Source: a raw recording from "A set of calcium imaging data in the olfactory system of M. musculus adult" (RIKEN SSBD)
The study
In vivo two-photon GCaMP imaging of sensory neuron cell bodies, their axon terminals in glomeruli, and mitral/tufted cells, comparing activity during different nasal airflows and odors at several dilutions.

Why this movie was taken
It is one trial of a series pairing odors (acetophenone, guaiacol) with periodic or continuous airflow. It was not chosen for what it shows and may be uneventful. Here: living adult mouse olfactory bulb, mitral/tufted cells (dendrites in glomeruli, inferred); acetophenone 1:100 and periodic airflow, one artificial sniff per 0.6 s (both inferred from labels, the sniff period also from the series' signals). Both panels show the same 509 x 24 µm strip, 0.66 µm per pixel. Top: GCaMP fluorescence (gray, variant not recorded). Bottom: dF/F against the 47-52 s mean, 4 µm blur: black no change, red +30%, yellow +80%, white +150% or more, blue -25%, cyan -50%. 207 frames, 0.106 s apart, each the mean of 3 scans, cover 47.0-68.8 s of a 76 s recording. Stimulus times are not recorded; odor onset near 54 s is only an estimate from sampled trials of the series. No motion or bleaching correction, so tissue shifts can mimic signal changes; detector offset is not subtracted.

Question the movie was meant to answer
Does fluorescence change along the strip around the estimated odor time, where, in which direction, and does it follow the sniff rhythm?

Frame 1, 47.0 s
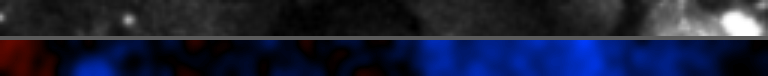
Mitral and tufted cells are the output neurons of the olfactory bulb. Each usually sends one apical dendrite into a single glomerulus, where it meets axons of sensory neurons sharing one odorant receptor. Spikes and synaptic input raise calcium in the dendrite, and GCaMP reports this as brighter fluorescence. Periglomerular and other interneurons inhibit the circuit, so an odor can also lower the signal. In other work, airflow alone drives many sensory neurons mechanically, and mitral/tufted cells follow the sniff rhythm without odor. This trial asks how acetophenone changes activity riding on artificial sniffs, probably one every 0.6 s.

The strip probably crosses several glomeruli. Broad, dim, fairly even patches suit dendritic tufts, the darker gaps could be borders or vessels, and the very bright compact body at one end may be a strongly labelled soma or thick dendrite.

The estimated odor onset is still about 7 s away, yet the tissue is not uniform. A long stretch from the central dark gap toward the bright body sits below its own baseline mean, by up to roughly a quarter, while the opposite end is slightly above. The low stretch could be in the trough between sniff responses, but tissue shift is possible, and one frame cannot show a rhythm.

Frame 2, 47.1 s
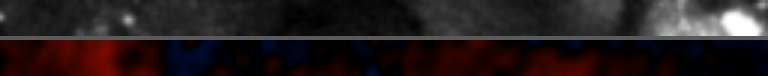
The mitral/tufted dendrites between the central dark gap and the bright body swing back within about 0.1 s, from up to a quarter below their baseline to near or slightly above it. The raw fluorescence of this roughly 200 µm stretch brightens too. With odor probably still about 7 s away, acetophenone is an unlikely cause. A sniff-driven volley from sensory neurons could raise dendritic calcium together across a glomerulus, and fast GCaMP variants can rise this quickly, so the trough-between-sniffs idea gains some support.

Tissue movement is a weaker rival. The bright body hardly changes, the landmarks stay within about 0.2 µm, and in other trials of this field with continuous airflow the same stretch shows almost no 0.6 s cycle, so the animal's own breathing or pulse would not lift it. Near the opposite end, small bright puncta rise as well while tissue on the other side of the isolated punctum dips slightly; glomeruli at different points of the sniff could give that pattern. Only a repeat near 0.6 s would link the rise to the sniff rhythm.

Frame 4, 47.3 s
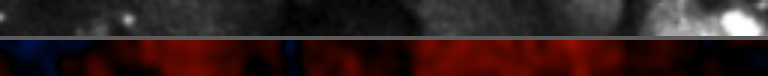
The mitral/tufted dendrites between the central dark gap and the narrower gap before the bright body continue to gain calcium, reaching roughly 15-20% above baseline by 47.2 s and holding near there at 47.3 s, with slight fading at the far edge. A climb of about 0.2 s followed by a brief plateau would suit a sniff-driven volley, still well before the estimated odor onset.

The rise now fills about 140 µm and weakens sharply at both gaps, narrowing the roughly 200 µm I gave earlier. That would suit one large or two neighbouring glomeruli, and the bright body and its surrounding neuropil change little.

The dim tissue between the bright punctum and the central gap rises about 0.1 s later, while the opposite end falls below baseline. Glomeruli can differ in sniff latency, so this may be real phase. The landmarks barely move sideways, which weakens lateral drift but not a focus shift. No full cycle has been seen yet.

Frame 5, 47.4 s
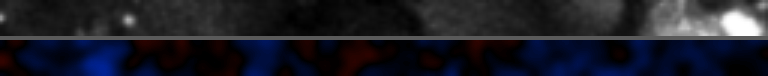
The mitral/tufted dendrites between the two gaps lose nearly all of their gain within about 0.1 s, dropping from roughly 15-20% above baseline to near it, and slightly below on the side toward the bright body. If this is calcium, the sniff-driven input has stopped, and the dendrites are clearing calcium, perhaps helped by interneuron inhibition. Rise, brief plateau and fall within 0.4 s could fit a 0.6 s sniff, but no repeat has been seen yet.

The speed is less odd than it looks. The baseline is an average, so if every sniff raises calcium, returning to it is only a partial decay of the last response, which even a moderately slow GCaMP can show. The dim tissue between the bright punctum and the central gap, which rose later, falls at the same moment, so any difference in its sniff latency must be small. Tissue beyond the punctum and around the bright body also dips. A shared vertical movement linked to breathing or pulse is unlikely, because the punctum and bright body keep their place and brightness and the field lacks this cycle in trials with continuous airflow.

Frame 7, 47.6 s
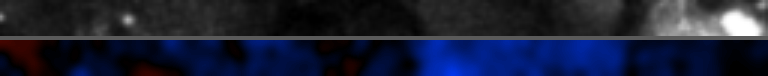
The mitral/tufted dendrites between the two gaps keep losing calcium signal and reach a trough, about 20% below their mean by 47.5 s. They stay low at 47.6 s, with slight recovery on the side toward the bright body. The baseline averages over several sniffs, so this probably marks the low point between responses, when sensory input has paused and calcium has been cleared; it need not mean active inhibition.

The same stretch was similarly low at 47.0 s, so low, high and low again now span about 0.5-0.6 s. This is the first near-complete cycle, and it fits the sniff period without odor, though one cycle does not establish a rhythm.

The dip stops sharply at both gaps, while the neuropil around the bright body falls only about half as far and the punctum stays clear. Such glomerulus-like confinement also speaks against a shared focus shift.

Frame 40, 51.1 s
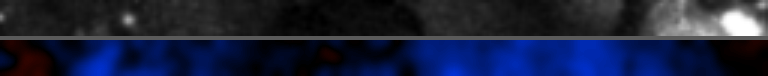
The mitral/tufted dendrites between the two gaps are still cycling without any sign of odor drive. They have peaked about every 0.6 s since 47.2 s, and in the latest cycle they leave a trough about 20% below their mean at 50.6 s, climb to roughly 20-25% above it at 50.9 s, and are low again by 51.1 s. So regular a repeat supports sniff-paced input, probably mechanical drive from airflow. The animal's own breathing is an unlikely source, because other trials of this field with continuous airflow lack the cycle.

Other glomeruli keep the same period at their own phase. The tissue beyond the bright punctum swings only about 5%, yet leads the dendrites between the gaps by about 0.12 s in cycle after cycle; the small patch beside the punctum swings about 16% and leads by about 0.07 s. The dim tissue toward the central gap also cycles weakly, about 5%, and trails by only some 0.04 s on average, less than one frame, so its lag is visible in some sniffs and not in others. Such stable differences point to separate sniff latencies, because a shared focus shift would move all of them together.

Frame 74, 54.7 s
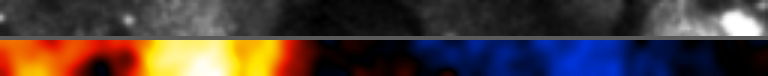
The mitral/tufted dendrites between the bright punctum and the central gap now respond strongly, probably to acetophenone. Their calcium signal jumps from near baseline at 54.6 s to about 80-150% above it at 54.7 s, across roughly 100 µm, the size of a glomerulus. The tissue beyond the punctum rises more weakly and patchily, probably a second glomerulus. The size dwarfs earlier cycling, the raw fluorescence brightens and landmarks stay put, so a focus shift is unlikely; timing fits the estimated onset.

The dendrites between the two gaps have kept their airflow cycle, peaking around 54.5 s and now near their usual trough, about 20% below baseline on the side toward the bright body and less on the side toward the central gap. They show neither clear excitation nor added inhibition so far. Their airflow response comes later in the sniff than the response beyond the punctum, so this single frame is too early to say whether their receptors bind acetophenone.

The newly responding dendrites showed only their usual small airflow rise, about 10%, at 54.5 s, so the odor response begins with this sniff rather than the last one.

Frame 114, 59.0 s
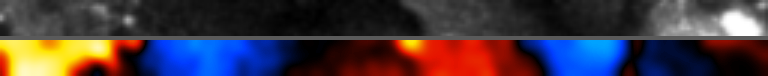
Acetophenone has driven three dendritic territories at almost the same moment, and they have since taken different courses. The mitral/tufted dendrites between the punctum and the central gap stayed near their peak until about 55.1 s without following the sniffs, then lost the response over about a second, crossed baseline near 56.2 s and now sit about 25-35% below it, less deeply right against the gap. Adapted or suppressed sensory input could explain this as well as local inhibition: in other work, strong odors often give fast-adapting input, and suppressed mitral/tufted calcium usually goes with suppressed glutamate release onto the dendrites (PMC8059884).

The tissue beyond the punctum instead fires with every sniff, mostly to about 90-120% on average and 150% at its strongest spots, returning to baseline between bursts as at 58.9 s. Dendrites just past the central gap joined within 0.1-0.3 s of onset and have since swung between about 15-30% and 100-120%, peaking 0.1-0.2 s later in each sniff. A rounded patch inside the central gap responds too, so part of that gap is a dimly labelled glomerulus, not only border or vessel.

Their neighbours toward the bright body keep the airflow cycle, but around a mean nearly 20% lower, which splits the stretch between the gaps into two units. Small spots at the territory borders stay bright between sniffs. The punctum about 20 µm away does not move, so they are probably cells or processes with sustained calcium.

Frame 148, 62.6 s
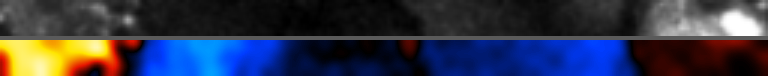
The odor's hold on the strip ends in one territory and changes phase in another. The dendrites just past the central gap fire their last strong burst at about 60.4 s, are below baseline by 60.9 s and then only swing between about 20% below baseline and baseline. At the same time their neighbours nearest the bright body, which never stopped cycling, regain their level: they reach about 10% above baseline at 62.3 s and are low again by 62.6 s, much as before odor. Odor offset is unrecorded, but such a joint change suggests that acetophenone stopped near 60.5 s; the strongest guaiacol bursts in this field end at the same time.

Beyond the punctum, the burst due near 60.8 s fails. Firing resumes at 61.2 s and again exceeds 130% at 62.5 s, but in a different part of the sniff: before the gap these dendrites peaked about 0.2 s ahead of those nearest the bright body, and now they trail by about 0.25 s. The dendrites nearest the bright body peak on time at 60.5 and 61.1 s, so the airflow did not pause. Residual odor reaching the sensory neurons in another phase of the airflow is one possible cause.

Between punctum and central gap, the cells stay suppressed with almost no cycle, by about 30-35%, and by about 20% right against the gap. Bleaching and focus drift are unlikely, since guaiacol trials show no such fall here and landmarks stay put; weakened sensory input or continuing inhibition could explain it.

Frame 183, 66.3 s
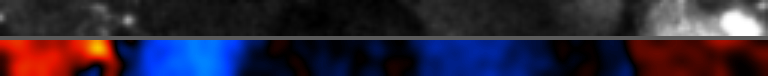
Part of the suppressed group has escaped, sniff by sniff. The mitral/tufted dendrites lying right against the central gap, a band about 30 µm wide, were about 20% below baseline at 62.6 s. From 63.5 s they rise about every 0.6 s, and from 64.1 s the bursts grow: averaged over the band, they reach about 10% at 64.1 s, 20% at 64.7 s, 60% at 65.3 s and 70% at 66.0 s, with nearly 90% in its core, before decaying by 66.3 s. Between bursts the band returns to slightly below baseline. The raw fluorescence brightens with sharp edges and landmarks stay put, so this is probably real calcium entry as sensory drive recovers from adaptation or inhibition eases.

Their neighbours toward the punctum stay about 30-35% below baseline. The stretch I treated as one unit after the shared surge therefore contains two, perhaps adjoining glomeruli or differently inhibited dendrites.

Beyond the punctum, the dendrites still follow the sniff but peak lower, near 90-100% at 66.1 s, suggesting waning odor drive or adaptation. The dendrites nearest the bright body keep their recovered airflow cycle, and those just past the central gap remain weak.

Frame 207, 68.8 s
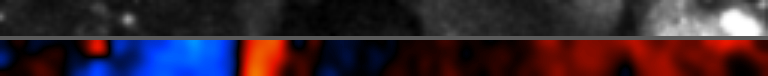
The mitral/tufted dendrites against the central gap now fire strongly with every sniff, and their bursts are still growing. Their calcium signal climbs from about 30% above baseline at 68.2 s to about 130% at 68.4 s, falls to about 20% at 68.7 s and is rising again at 68.8 s. Recovery of sensory input from adaptation, released inhibition or a preference for weak residual odor could explain a response that grows while others wane.

Their neighbours toward the punctum regain a small cycle from their low level: successive peaks rise from about 20% below baseline at 66.7 s to near it at 68.5 s, then sink back. They peak with the dendrites beyond the punctum, about 0.1 s after the band, so this is not light spilling over from the band. Sensory drive therefore reaches them again, so the inhibition or weakened input I proposed has become incomplete.

Beyond the punctum, the sniff peak has shrunk to about 80% at 68.5 s. Between the gaps, the dendrites nearest the bright body cycle at their pre-odor size, and those just past the central gap cycle slightly below their old mean. Both reach their trough as the cells beyond the punctum peak, so glomeruli recover separately but keep distinct sniff phases.

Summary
Mitral/tufted dendrites collect sensory input in glomeruli, shaped by local inhibition, and GCaMP reports the resulting calcium. Before odor, dendrites between the central gap and the bright body cycled by about ±20% every 0.6 s, probably driven by airflow; other glomeruli cycled more weakly at slightly different phases. At 54.7-55.0 s several territories responded almost together. The dendrites between punctum and central gap surged to 80-150%, lost this by about 56.2 s and then sat about 25-35% below baseline. Beyond the punctum, bursts followed nearly every sniff to the end, reaching about 150% at 58.4 s and waning to about 80% at 68.5 s. Dendrites just past the central gap burst to about 100-120% with each sniff until 60.4 s, then were weak. Those nearest the bright body kept cycling, at a mean nearly 20% lower until about 61 s. From about 64 s a narrow band against the central gap escaped suppression, its bursts growing to about 130% at 68.4 s. Different odor drive, adaptation and inhibition per glomerulus could explain these separate courses.

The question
Yes, clearly for change, place and direction, and largely for the rhythm. Fluorescence changes abruptly at 54.6-54.7 s, close to the estimated odor onset. It rises strongly beyond the punctum, briefly between punctum and central gap before a long drop, and between the gaps it rises on one side and falls in mean on the other. Most responses repeat about every 0.6 s, the inferred sniff period; the initial surge does not. The small pre-odor cycle is probably an airflow response, because trials of this field with continuous airflow lack it and landmarks move by only about 0.2 µm. The long drop is not bleaching, since guaiacol trials show little of it there. A joint change near 60.5 s suggests odor offset. Without recorded valve or airflow times, this trial cannot prove that, or separate a pulsed odor from pulsed air; bursts continue at 0.6 s even in the continuous-airflow odor trials.

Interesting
1. The rhythm beyond the punctum skips near 60.8 s and returns in another phase. It had peaked about 0.2 s ahead of the dendrites nearest the bright body and afterwards trails them by about 0.25 s. Those dendrites peaked on time at 60.5 and 61.1 s, so airflow did not pause, and the other acetophenone trial repeats the shift. Sure of the shift, unsure of cause: residual odor may reach the sensory neurons in another airflow phase. Test: record nasal pressure and odor concentration, and image the sensory axons.

2. The band against the central gap strengthens late, as other responses wane, and does so in the repeat trial too. Sensory input recovering from adaptation, rebound from inhibition, or a preference for low concentration could explain it. In other work, mitral/tufted suppression mostly mirrors reduced glutamate input (PMC8059884), which slightly favours the first. Fairly sure it is real activity, unsure of mechanism. Test: repeat across dilutions, image glutamate or the sensory axons, and block GABA receptors locally.

3. Airflow and odor responses are unequally matched. Beyond the punctum most tissue follows airflow by only about 5% yet bursts to 100% or more with odor, while the dendrites nearest the bright body follow airflow by about 17% and are only lowered by odor. Tentative, as one strip was sampled. Test: map airflow-only and odor responses over many glomeruli.

